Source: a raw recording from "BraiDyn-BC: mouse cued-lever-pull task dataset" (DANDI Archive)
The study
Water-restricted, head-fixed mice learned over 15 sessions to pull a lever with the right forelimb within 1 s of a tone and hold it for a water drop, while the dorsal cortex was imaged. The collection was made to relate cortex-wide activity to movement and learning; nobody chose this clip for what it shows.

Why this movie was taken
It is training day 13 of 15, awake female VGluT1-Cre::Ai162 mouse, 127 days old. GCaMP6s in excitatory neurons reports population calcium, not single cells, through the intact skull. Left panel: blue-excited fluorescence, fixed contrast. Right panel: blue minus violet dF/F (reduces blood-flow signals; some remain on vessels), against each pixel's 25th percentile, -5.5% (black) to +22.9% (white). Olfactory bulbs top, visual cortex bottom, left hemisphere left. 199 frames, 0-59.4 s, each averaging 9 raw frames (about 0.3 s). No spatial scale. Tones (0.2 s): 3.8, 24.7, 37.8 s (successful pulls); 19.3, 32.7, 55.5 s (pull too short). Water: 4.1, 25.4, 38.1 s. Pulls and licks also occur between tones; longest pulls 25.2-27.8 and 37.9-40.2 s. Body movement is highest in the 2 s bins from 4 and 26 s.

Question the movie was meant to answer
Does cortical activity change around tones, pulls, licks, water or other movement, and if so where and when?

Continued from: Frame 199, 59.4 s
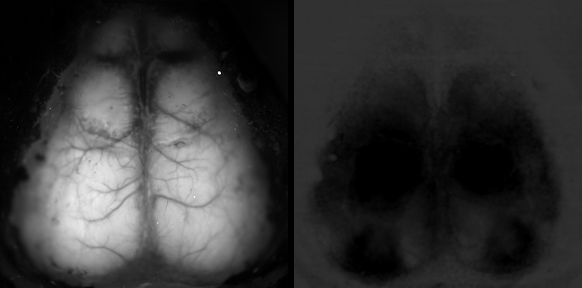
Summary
Excitatory networks of the dorsal cortex moved between two recurring patterns, which GCaMP6s followed with a lag. In a divided state, calcium rose in visual, retrosplenial and medial frontal cortex while probable limb somatosensory cortex was low. It appeared at about 3.0, 13.5, 16.5-17.1, 18.9, 31.8-33.0, 37.2-37.8, 45.6, 53-54, 55.5 and 58.5 s. In the other, probable orofacial and lateral frontal cortex, then limb cortex, became active, as after the tones at 3.8, 19.3 and 55.5 s and during the long pulls near 27 and 40 s. Limb, lateral frontal and orofacial calcium rose with body movement across the clip (correlations 0.64-0.79), so movement and returning body feedback probably drive this second pattern, and stillness favours the first. Visual cortex burst within about 0.3 s at 3.0, 16.5, 18.6, 31.8 and 36.9 s, and strongly at 54.0, 55.8 and 58.5 s. The hemispheres were largely matched, as bilateral ongoing activity is in other mice (PMC6510533), suggesting shared thalamic, callosal or neuromodulatory drive. The movie ended in a nearly cortex-wide low at 59.4 s.

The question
Partly. Activity changes around task events: visual and midline activity gives way to lateral frontal, then limb activity (3.9-5.7, 19.5-20.7, 55.8-57.3 s). Two of these three sequences lacked water, so reward is not required. Left limb cortex led after the pulls at 19.4, 33.2, 37.9, 46.0 and 55.7 s, fitting right-forelimb feedback. The right led after 3.9 s and the sides were equal for most of the 25.2 s hold, so other movement contributes. Five of six tones met a divided state, 24.7 s being the exception. It also arose away from tones, before uncued pulls (13.5, 45.6 s) and with no pull to follow (58.5 s), so it is no specific anticipation signal. Pulls within active bouts (7.0, 8.8, 43.0 s) began without it. In other mice, movement falls and cortical calcium dips before self-initiated pulls (PMC9671502). Six trials, overlapping events and 0.3 s averaging prevent separating tone, pull, lick and water. Learning cannot be judged from one session.

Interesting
1. Visual cortex bursts bilaterally, even from unequal starts (31.8, 54.0 s), and can collapse without a tone (16.5-17.1, 54.3-54.6, 58.8-59.1 s). Abrupt bilateral rises also occur in another mouse of this line that neither pulled nor licked, so the action is not needed. A shared thalamic, eye-movement or state-related drive could explain them. Epileptiform events occur in some GCaMP6 lines, but they are usually weak in visual cortex (PMC5604087). The bursts are fairly certain; their cause is not. Eye and pupil video, darkness and visual thalamus silencing would test it.

2. Limb cortex usually falls before or as midline networks rise, but the order and depth vary: limb quieting led at 16.5-18.9 and 52.2-54.0 s, whereas visual activity led the deep limb fall at 58.2-58.5 s. In the still mouse limb and midline cortex mostly rose together, so stillness may not be the only cause. Confidence is moderate. Frame-by-frame body video, unaveraged imaging and limb-nerve block would test feedback against network competition.

3. Broad lows follow visual bursts (17.7-18.3, 54.6-55.2, 59.1-59.4 s), and a new burst followed the first two. They could reflect a slow down-state-like rhythm, perhaps drowsiness. Confidence is low, because residual blood signal could contribute, there are only three cases, and a low at 41.4 s followed limb activity instead. Simultaneous electrical recording, pupil size and GFP-only controls would test this.

